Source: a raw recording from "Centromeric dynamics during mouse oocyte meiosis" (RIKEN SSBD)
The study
Confocal time-lapses of mouse oocytes in meiosis, collected to follow SUMO, PIAS ligases, Sgo2 and PP2A at centromeres, and centromeric cohesion.

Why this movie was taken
It is one of several recordings of oocytes expressing mNeonGreen-PIAS1(dn)-CENP-C; others in the set express mNeonGreen-CENP-C without PIAS1(dn), presumably as the comparison. PIAS1(dn) is the dominant-negative C350S form of this SUMO ligase; joining it to CENP-C, a centromere protein, is presumably meant to bring it to centromeres. Green is the fusion; magenta is H2B-mCherry (chromosomes). One fluorescence panel, no transmitted light: a maximum projection of 10 planes 2.7 µm apart, so depth is lost and objects at different heights can overlap. Field 30 µm, 0.068 µm per pixel; 45 frames about 20.1 min apart, 0 to 882.5 min, so fast events can fall between frames. The stage at the first frame is not recorded, and no treatment time is given. Whole-field jumps are probably the microscope re-centring. Frames are smoothed, gamma 0.8, with fixed contrast per channel for this movie alone; a weak channel can show mostly background, and bleaching is uncorrected. The recording was not chosen for what it shows.

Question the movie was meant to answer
In an oocyte expressing this fusion, how do the chromosomes and the green signal behave over time, and where is the green signal relative to the chromosomes?

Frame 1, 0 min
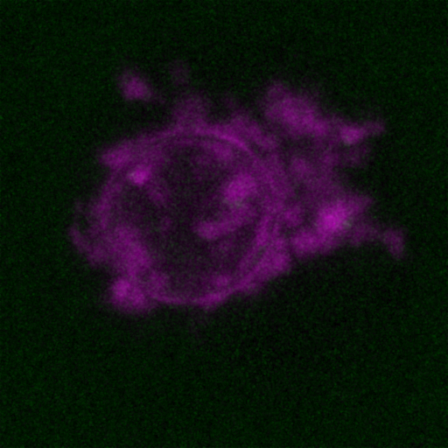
This mouse oocyte is still in prophase I arrest, or only just leaving it: its chromatin has not condensed into separate bivalents and its nucleus still looks closed. H2B-mCherry marks a shell of chromatin about 11 µm across around a dark, H2B-poor body. That is the arrangement known from full-grown oocytes, where chromatin and clustered pericentromeric heterochromatin wrap the large nucleolus. Strands and denser clumps extend beyond the shell, probably chromosome arms and chromocentres in the surrounding nucleoplasm. The patches that seem to lie inside the ring may sit above or below the nucleolus, since depth is projected.

The envelope is unlabelled, but the haze in the fusion's channel is about a third weaker over a round area some 22–24 µm across that contains the chromatin than in the cytoplasm. An intact envelope that keeps the fusion out would do this, although part of the haze could be autofluorescence. Inside, only four or five very faint foci appear, some beside dense H2B clumps, so a little fusion may already sit at centromere clusters.

On resumption of meiosis, the envelope normally breaks down, the nucleolus disperses and the bivalents condense and align on a spindle. At anaphase I, separase cleaves arm cohesin and homologues part, while Sgo2–PP2A protects centromeric cohesin so that sister chromatids stay together until meiosis II. The fusion is presumably meant to place catalytically dead PIAS1 at centromeres, testing whether local SUMOylation matters for this behaviour.

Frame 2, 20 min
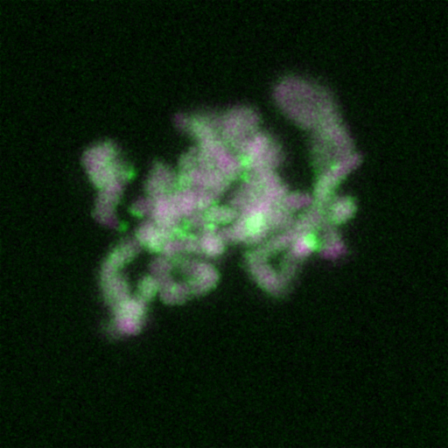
The oocyte has left prophase arrest: its chromatin has condensed into thick, separate bivalents, and the shell around the nucleolus is gone. The fusion-poor nuclear area is gone too, so the nuclear envelope has almost certainly broken down, normally a consequence of Cdk1 activation. Several chromosomes form open loops or bent rods, as expected of homologues held by chiasmata and arm cohesin, though overlap in projection could make some loops. They remain tangled, with no plate, which fits prometaphase I.

The fusion now coats the chromosomes along their arms and concentrates in bright foci. Small foci, some at chromosome edges or tips, fit the centromeres of telocentric mouse chromosomes. Two much larger ones could be clustered centromeres or aggregates. The arm signal shows that targeting is not purely centromeric. PIAS1 itself need not cause this, because oocytes of this dataset that express CENP-C alone also show an arm coat soon after condensation, though less strongly relative to their foci; overexpression is an alternative.

The rise follows directly on loss of the nuclear barrier, so a cytoplasmic pool that was shut out has probably bound the chromosomes; new synthesis alone is less likely to act so fast.

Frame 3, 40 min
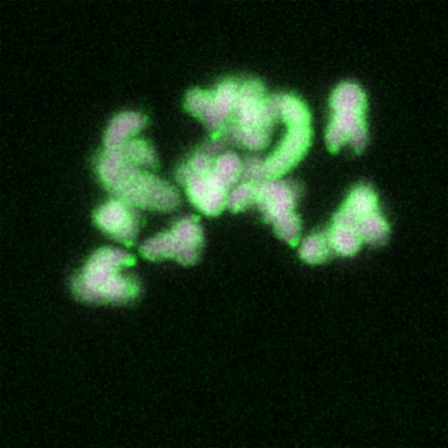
The bivalents have condensed further and come apart from one another: the tangle at 20 min is now a set of short, thick, smooth-edged bodies about 2 µm wide, probably through continued condensin-driven compaction. They spread over roughly 21 µm with no plate, so this is still early prometaphase I. One isolated bivalent has a joined body and two short, splayed ends tipped with fusion foci, fitting paired centromeres of homologues still linked by chiasmata.

The fusion has brightened strongly along whole chromosomes, with arm signal nearly twice that at 20 min, while the haze in the surrounding cytoplasm has fallen by about a fifth. Chromosomes are therefore probably still drawing fusion from the cytoplasm, although bleaching could add to the fall. It outlines many bivalents around an H2B-rich core, suggesting a surface coat, though a brighter channel also looks wider. Small foci remain at several tips, but arm signal now dominates, so targeting is far from centromere-specific. The two large foci are no longer distinct; they may have been centromere clusters that separated or aggregates that dispersed, or the brighter coat may hide them.

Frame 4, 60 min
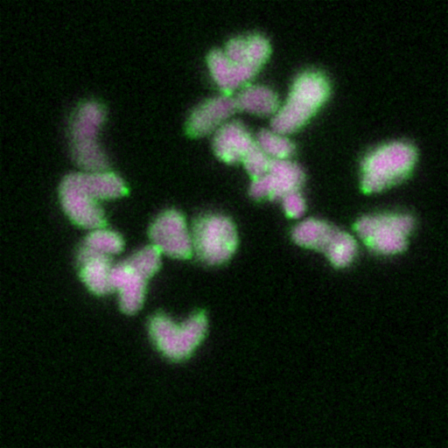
The bivalents are spreading out and separating as individuals, still in early prometaphase I. Their territory has widened from about 21 × 15 µm to 24 × 22 µm, and they lie in loose chains with no plate. In other mouse oocytes, bivalents at this stage are moved over the surface of a growing, still apolar ball of microtubules (PMC12457643), so that is a likely cause here, though the spindle is unlabelled. Homologues remain linked: one V-shaped bivalent is joined at its apex and carries fusion signal at both tips, as expected if a chiasma lies far from the telocentric centromeres.

The fusion has started to leave the arms: their signal is down by about a third since 40 min, but a clear coat still covers every bivalent, so loading has passed its peak rather than gone. Foci stand out again at many tips, fitting stable CENP-C-based binding at centromeres and looser binding on arms. Mitotic kinase activity might release the arm pool; bleaching alone should not favour foci, although losing the surrounding haze also makes them more conspicuous.

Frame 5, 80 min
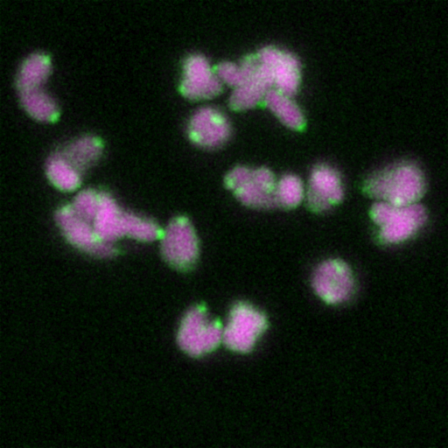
The bivalents continue to separate and shorten in prometaphase I, and many now appear to turn their centromeres inward. Their territory has lengthened to about 27 × 21 µm, with wide gaps between groups and no plate. Fusion foci face the interior on the C-shaped bivalent at one flank, the V-shaped one opposite the upper cluster and the pair at the far side. In other mouse oocytes, early kinetochore–microtubule interactions draw chromosomes into a belt with centromeres inward and arms outward; this may be its beginning, but a central row of bivalents and the projection make it uncertain.

The fusion has faded further along the arms while the tip foci persist, supporting an exchangeable arm pool and more stable centromere binding. Two foci now mark several bivalents, one at each end of the C-shaped one, as expected for homologous centromeres. These bivalents remain joined, so arm cohesion and chiasmata are evidently still holding there.

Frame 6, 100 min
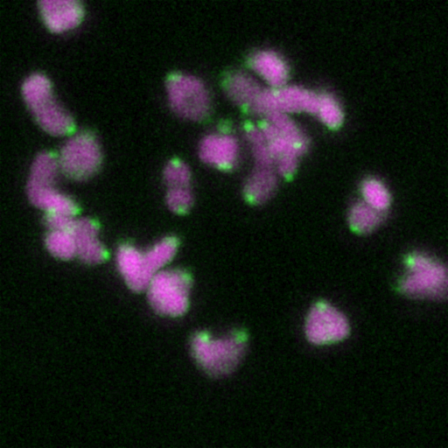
The bivalents have cleared from much of the interior and now lie in a broken ring around a chromosome-poor space, strengthening the reading of a prometaphase belt. The central row at 80 min is gone, and the ring now exceeds 28 µm, with bivalents cut off at two edges of the field. In other mouse oocytes, a growing microtubule mass pushes arms outward while kinetochores engage it from within; that is probably happening here. Most flank bivalents fit, notably the U-shaped one at the far side with both fusion foci facing inward, but the crowded upper cluster is mixed, with some foci facing outward.

One rod-shaped bivalent inside the ring carries a focus at each end, as expected of linked homologues with opposed centromeres, though tension cannot be inferred.

The fusion has thinned further on arms, so foci now dominate. Several sit at or just beyond the H2B edge, fitting kinetochore-proximal centromeres; a few small ones near the upper cluster have little H2B and could be centromeres or aggregates.

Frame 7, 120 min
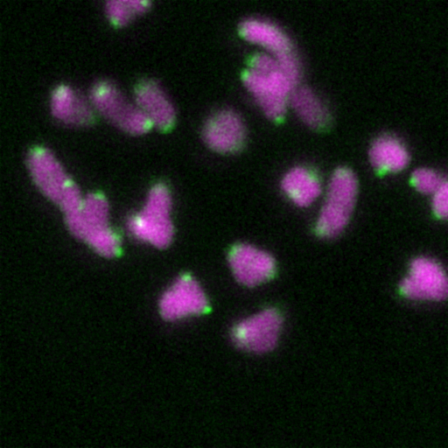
The bivalents are being rearranged and reoriented in prometaphase I, with no plate yet. The crowded upper cluster has loosened, and most bivalents now stand alone. More of them are rods or ovals with a fusion focus at or near each end, including the neighbouring rods in the upper row and the oval near the lower middle, as expected of homologous centromeres facing apart while chiasmata hold the arms. Kinetochore–microtubule pulling could be straightening them, but their axes share no direction across the group, so stable common biorientation is unlikely.

The broken ring is less clear, with bivalents again inside it, so the belt inferred at 100 min was at most transient or partly a product of viewing angle. Inward-facing centromeres persist on only some flank bivalents.

The fusion remains focal, with a faint arm coat. The chromatin-poor foci near the upper cluster are no longer evident, favouring centromeres that moved over persistent aggregates. No homologue separation is visible, although some bivalents leave the field.

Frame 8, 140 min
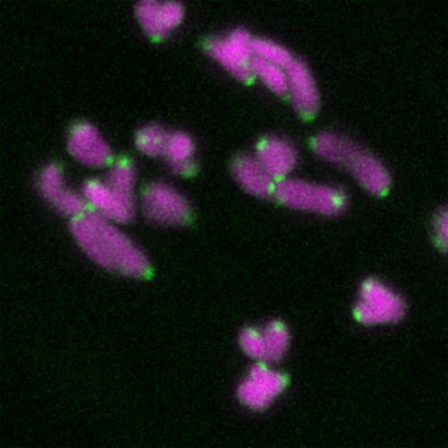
Kinetochore–microtubule pulling is probably now stretching some bivalents in prometaphase I. Several, including the tapered one on the left flank and the curved one on the right, form rods about 6 µm long with a fusion focus at each end, longer than the clearest isolated rod at 120 min (about 4 µm). Many of these, including the ovals near the left group, now share a roughly similar diagonal axis, unlike at 120 min, so a common spindle axis may be emerging. There is still no plate, and the large movements prevent reliable tracking of individuals.

Orientation remains mixed: the two lowest bivalents and the triangular one beyond them carry both foci on their inward side, so they do not look bioriented. Some neighbours' foci meet, perhaps on shared microtubule bundles or only in projection.

Elongated homologues remain joined, so chiasmata and arm cohesion evidently hold. The fusion stays at centromeres, with very little left on arms.

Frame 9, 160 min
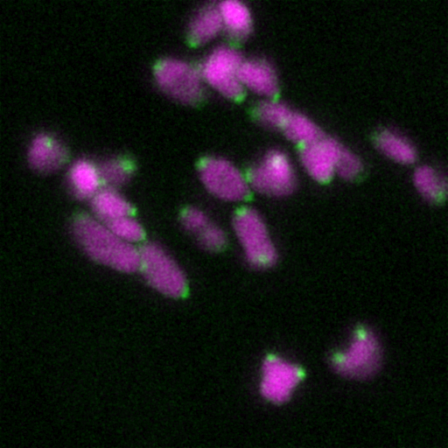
More bivalents are lining up along a shared axis in prometaphase I, which strengthens the idea that an unlabelled spindle is becoming bipolar and kinetochores are engaging opposite sides. The left-flank rods, the central oval, the small rod below it and the right-hand bivalent lie on roughly the same diagonal, most with fusion foci near opposite ends. Their centres remain scattered, so alignment along the axis is preceding any gathering into a plate. The steeper central rod and the crowded upper group do not fit as neatly.

The right-hand bivalent, probably the curved rod from 140 min, is still about 6 µm long but now pinches to a faint waist, with one focus at each outer tip. Homologues pulled apart around a distal chiasma would look like this; premature separation cannot be excluded, but the neighbours remain joined, so this is not general anaphase.

The two lowest bivalents still turn both centromeres inward, lagging in biorientation. The fusion remains centromeric.

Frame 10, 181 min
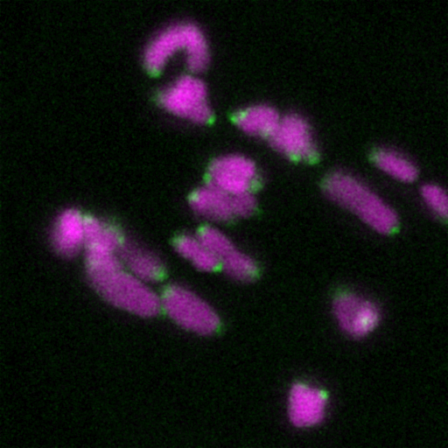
Kinetochore–microtubule attachments are probably still being corrected in prometaphase I, with more bivalents orienting along the shared diagonal axis but no plate gathering. The two small rods near the centre now lie parallel, each with a fusion focus at both ends, so the steep central rod of 160 min has probably swung into line. A rod about 6 µm long on the right flank shares this axis.

Biorientation remains uneven. The horseshoe bivalent in the upper group turns both centromere-bearing ends inward, and the lowest bivalent still carries both foci on its inward side. Its former companion now has one focus at its inner end and another over its body, so it may be rotating or simply viewed from a new angle.

The waisted right-hand bivalent now shows a narrow dark gap, making early homologue separation more plausible, although a thin chiasmatic link could be unresolved and its outer end leaves the field. The other clear rods remain joined, so general anaphase has not begun.

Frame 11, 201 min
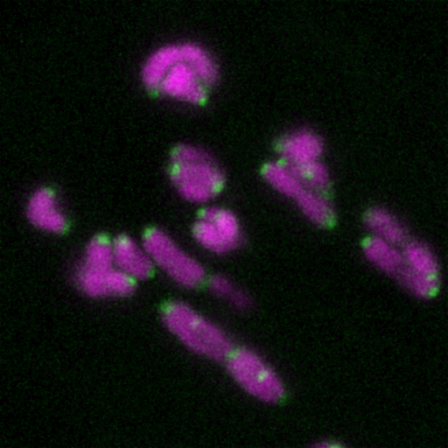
Stretched, apparently bioriented bivalents now coexist with bent, lagging ones, so the oocyte is still in prometaphase I. Kinetochores are probably still exchanging and correcting their microtubule attachments. Rods about 5–6 µm long lie on the same diagonal axis near the centre, in the lower chain and on the right flank, most with fusion foci toward both ends. Their centres stay spread across the field with no plate, so the common axis persists without congression.

On the left flank, a curved bivalent and a V-shaped one carry both foci on their inward side, and the upper horseshoe still bends inward around a compact neighbour. Their centromeres face apart less than those of the rods, which suggests they are not yet bioriented.

The separated right-hand halves from 181 min are no longer evident. The right flank now holds closely apposed rods, so early homologue separation is less supported, although movement or overlap prevents certain tracking. The fusion remains mainly centromeric.

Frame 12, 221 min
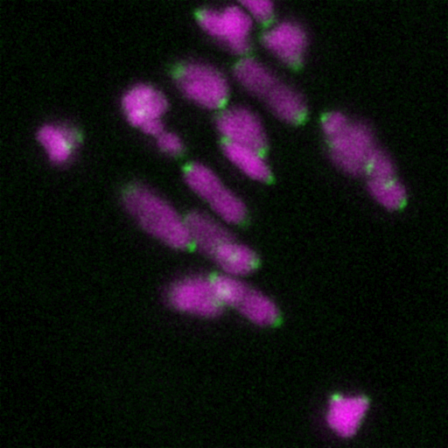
Most bivalents are now gathering between the two ends of a shared axis, so the unlabelled spindle is probably bipolar and congression is beginning in late prometaphase I. The diagonal rods and ovals lie side by side in a loose, staggered band, many with fusion foci at opposite ends, as expected of bioriented homologues. The band is still too deep along the axis to be a metaphase plate.

Two compact bivalents remain outside it, on opposite flanks and about 27 µm apart on a line nearly parallel to the rods. Both turn their two foci toward the main group. They are probably near opposite spindle poles, with both homologues attached to the nearer pole or not yet stably attached.

The upper horseshoe and left V-shaped bivalent are no longer recognisable, perhaps reoriented. One rounded bivalent has a thin neck to a small lobe, from either stretching or overlap. The rods, up to about 6 µm long, remain joined, so there is no general anaphase, and the fusion stays centromeric.

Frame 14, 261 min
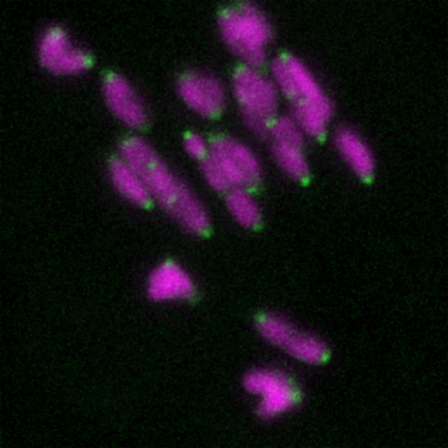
Alignment on the probably bipolar spindle has improved, but congression is incomplete, so this is still late prometaphase I. About a dozen bivalents now lie nearly parallel in a broad band, most with fusion foci toward opposite ends, as expected of bioriented homologues. They remain staggered over roughly 11 µm along the axis, so this is not yet a metaphase plate.

Three bivalents lie apart from the band on one side, where only one was clearly isolated at 221 min. The two newcomers are probably the lowest pair from that group, suggesting that some bivalents slipped out or failed to follow. One is a straight rod with a focus at each end, so biorientation need not mean congression. The V-shaped one keeps its foci together at its apex, suggesting both homologues face one pole. An L-shaped bivalent also remains off the opposite side.

At 241 min two rods 4–5 µm long lay end to end at the band's flank, separated by a narrow gap, each with a single focus at its outer tip; one such rod remains there now. A homologue pair that lost its link early would look like this, but the two together hold as much H2B as the largest bivalents, so neighbours with one hidden focus each are also possible. The other rods stay joined, so this is not general anaphase, and the fusion stays centromeric.

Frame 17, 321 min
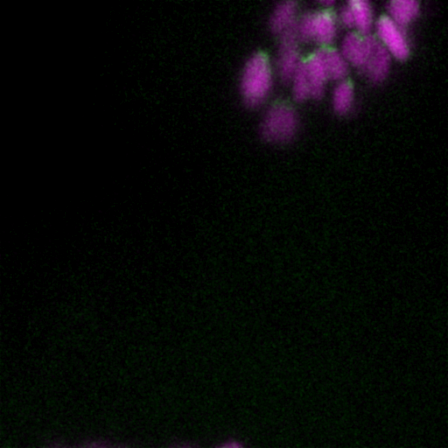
The oocyte has entered anaphase I within the last 20 min: homologues have parted and are moving to opposite poles, which implies that APC/C has activated separase and arm cohesin has been cleaved. Instead of rods with a fusion focus at each end, one group holds about a dozen shorter bodies, mostly about 2.5–3.5 µm long. Many carry fusion signal only on the side away from a chromosome-free gap of about 20 µm, so centromeres lead and arms trail. This group lies near the edge of the cytoplasmic haze, so it is probably bound for the polar body; the bodies just entering the field across the gap are probably its partners. The sister chromatids seem to travel together, as protected centromeric cohesin would allow, but they are not resolved.

Bivalents closed into a band by 281 min, yet at 301 min it was still about 13 µm deep. One compact bivalent lay about 12 µm beyond it, and a rod near the band had a single visible focus at its poleward tip, perhaps a homologue already parted. Anaphase thus began with incomplete alignment. The mouse oocyte checkpoint tolerates an occasional misaligned bivalent (PMC3898714), so this need not mean a weakened one. About five hours after condensation is not clearly early either: a CENP-C-only oocyte of this dataset divided after roughly 4.5–6 h.

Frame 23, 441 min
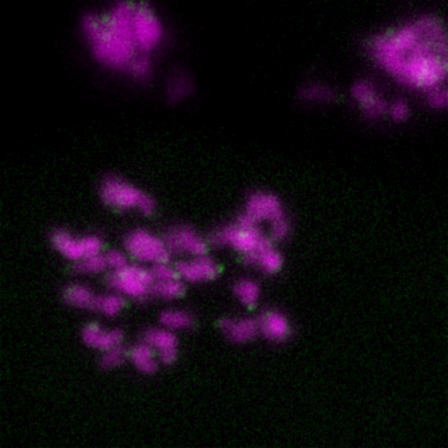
The oocyte has finished meiosis I without rebuilding an interphase nucleus and is now in early meiosis II, probably prometaphase II. Its retained chromosomes clumped by 341 min and were tightest at 361–381 min (about 9 × 5–7 µm), before loosening at 401 min and separating as individuals from 421 min. Low, then recovering, Cdk1 activity and assembly of a second spindle usually drive this sequence, although neither is labelled.

The fusion recoated whole chromosomes during this exit: relative to H2B, arm signal rose about threefold from 301 to 381 min, then fell back by 401 min, leaving foci. Total signal per H2B also doubled, so clumping alone does not explain it. Arm binding when mitotic kinases are low would fit. CENP-C alone also recoats arms in a comparison oocyte, so PIAS1 is not needed.

Chromatin beyond the edge of the faint cytoplasmic haze is most likely in the first polar body, confirming the anaphase I reading. It now forms two main masses plus small strays, perhaps because the polar body is fragmenting or its chromosomes are scattering.

In the oocyte, roughly twenty overlapping bodies spread over 16 × 14 µm without a plate. Some bodies at 421 min carried two neighbouring foci, as dyads with joined sisters would. Short bodies with one focus could be single chromatids or dyads seen edge-on, so premature sister separation cannot be judged.

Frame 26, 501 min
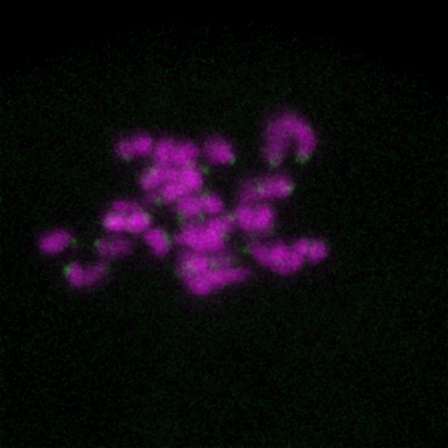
The oocyte is still in prometaphase II: its chromosomes are being shuffled, probably by the second, unlabelled spindle, without forming a plate. They gathered into a more compact group about 12 × 13 µm at 481 min, then spread into an irregular patch about 20 × 13 µm, although rotation could exaggerate this change. The polar body chromatin has left the field, most likely through re-centring.

A horseshoe at the group's edge, recognisable since 481 min, has fusion foci at its two inward tips, about 2 µm apart, and an arc about 7 µm long. At 481 min its H2B content matched an average meiosis I bivalent, almost twice that of an average dyad. It could therefore be a bivalent whose homologues never parted, or two dyads touching by their arms. A lone dyad would normally keep its centromeres together.

Near the opposite edge, two short bodies point single foci toward each other across a gap of about 1.6 µm. The fully isolated one, about 2.5 µm long, holds only about half the H2B of an average dyad, which favours a freed single chromatid, though a dyad of a small chromosome is possible. The weak fusion signal remains at many tips and inner edges.

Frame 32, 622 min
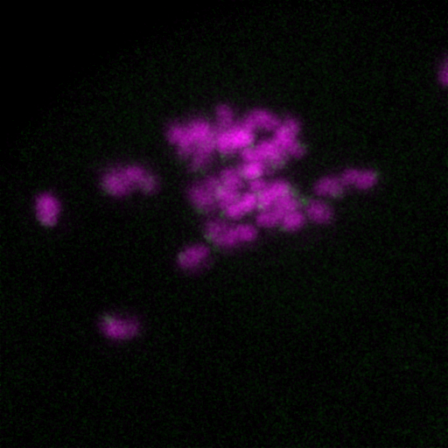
Chromosomes in this meiosis II oocyte briefly gathered, but a stable plate did not hold. At 521 min most lay in a band about 12 µm long with a dense core about 5 µm wide, probably near-complete congression on an unlabelled bipolar spindle, or a broad array seen edge-on. By 542 min the group looked about 11 µm across in both directions, which spindle rotation could explain. Rotation alone does not explain the increase in scattered bodies: strays lay on opposite sides by 542 min, several were present by 562 min, and they remain well outside the main group now.

No two daughter sets have parted, so this is not anaphase II. The small strays, about 2–3 µm long, typically hold about 0.6 of the H2B of an average dyad and less than a third of that of a meiosis I bivalent. Many are therefore probably single chromatids freed by premature loss of centromeric cohesin, although dyads of small chromosomes could be among them. Most show at most one fusion focus, which agrees but is weak evidence, because the signal is now too faint for centromere counting. Fading could reflect bleaching or loss of the fusion.

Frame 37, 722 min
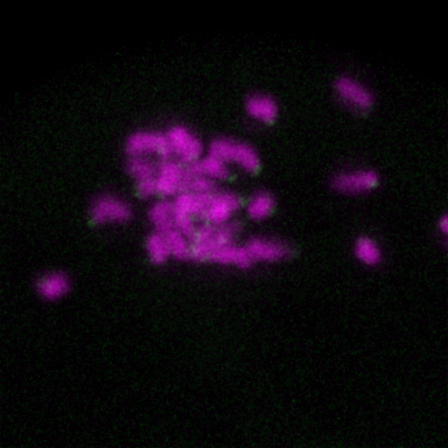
The oocyte stays in meiosis II with its chromosomes only loosely gathered, and some are probably being drawn poleward rather than held at the equator. Most packed into a mass about 11 µm across at 682 min and a band of similar length but only about 6–7 µm wide at 702 min; neither lasted. The main group is again irregular, with about eight outlying bodies on opposite flanks, although strays crossing the field edge make the count unreliable.

Several outliers carry a fusion focus on the side away from the main group, and rods projecting from it have done so since 662 min. Centromeres leading and arms trailing fit kinetochore pulling. These bodies, about 2–3 µm long, mostly hold 0.5–0.7 of an average dyad's H2B, so many are probably single chromatids freed by loss of centromeric cohesin; a few may be small dyads attached to one pole. In eggs whose cohesin was partly removed, freed chromatids likewise scatter along the spindle and often rejoin the main mass (PMC9858517).

The bulk has not divided, so this is not a general anaphase II. Emi2-dependent arrest, normal in unfertilised mouse eggs, could explain the persistence.

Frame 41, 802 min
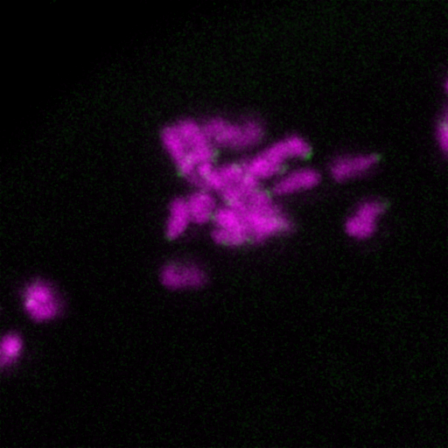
The meiosis II spindle is still pulling chromosomes apart along one axis without a coordinated anaphase II. The main group slanted into an irregular oblique band at 742–762 min, opened into separate, roughly parallel rods by 782 min, and has now partly closed again without making a plate.

On both flanks, projecting rods and nearby outliers usually carry their fusion focus at the outer tip, strengthening the view that kinetochores are being drawn to opposite poles while arms trail. Chromosomes farther out turn their foci in mixed directions, as if they had reached a pole region or lost stable attachment.

Two rods about 3 µm long now lie end to end on one flank, with foci at their opposite ends. Sister chromatids parted after loss of centromeric cohesin would look like this, but so could neighbouring dyads. A side-by-side pair among the distant strays at 762 min suggests that some remain joined dyads. The fusion persists weakly at centromeres.

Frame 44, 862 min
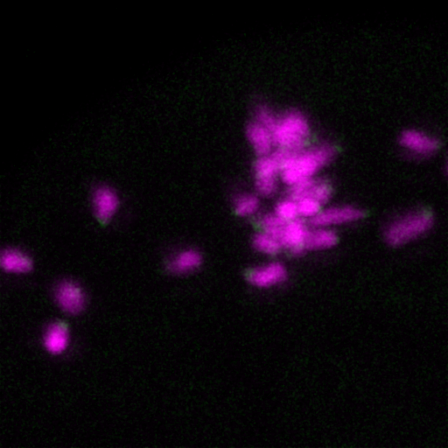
The meiosis II spindle has again drawn most chromosomes into a band, but a set of outliers remains on both flanks, so congression and poleward escape still coexist. The main group was a broad block at 822 min and an oblique array of rods at 842 min, then narrowed to about 10 µm long and 5–6 µm wide. Similar bands have dissolved before, so this need not be a stable metaphase II plate.

Kinetochore pulling is clearest in a rod that tapered to a fusion-marked outer tip at 842 min. A thin projecting rod has that form now, and nearby outliers on both flanks still mostly lead with their centromeres. However, two bodies on one flank turned their foci inward at 822 min, so attachment there probably changes and the poleward bias is weaker than I suggested at 802 min.

The distant strays, about 2–2.5 µm long, still face mixed directions. They may be freed chromatids or uncongressed dyads; no coordinated anaphase II is visible.

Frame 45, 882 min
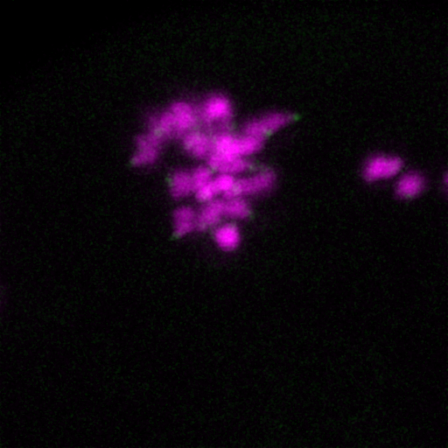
The meiosis II spindle has let the band loosen again, so the 862 min alignment was another transient congression. The main group stays about 10 µm long but now opens into separate rods, 7 µm across below and up to about 11 µm where rods project. Kinetochores still appear to pull both ways: a rod on one flank tapers to a fusion focus at its outer tip, and a chain of bodies opposite ends in an outer focus.

The near outliers on one flank are gone. Some may have rejoined the group, but recentring and loss from the imaged depth are alternatives. On the other flank, two strays now almost touch, about 4–5 µm beyond the group; together they hold more H2B than one typical dyad, so they are more likely neighbours than a single dyad.

The recording ends with no coordinated anaphase II, roughly seven hours after individual chromosomes reappeared. Emi2-dependent arrest could explain the persistence, but the lack of a stable plate and the low H2B content of many strays point to lost centromeric cohesion, with faulty attachment as an alternative. The weak fusion remains centromeric. In a comparison oocyte expressing CENP-C alone, meiosis II chromosomes stayed in one compact, ordered group of mostly paired bodies, which suggests a link to the fusion without proving it.

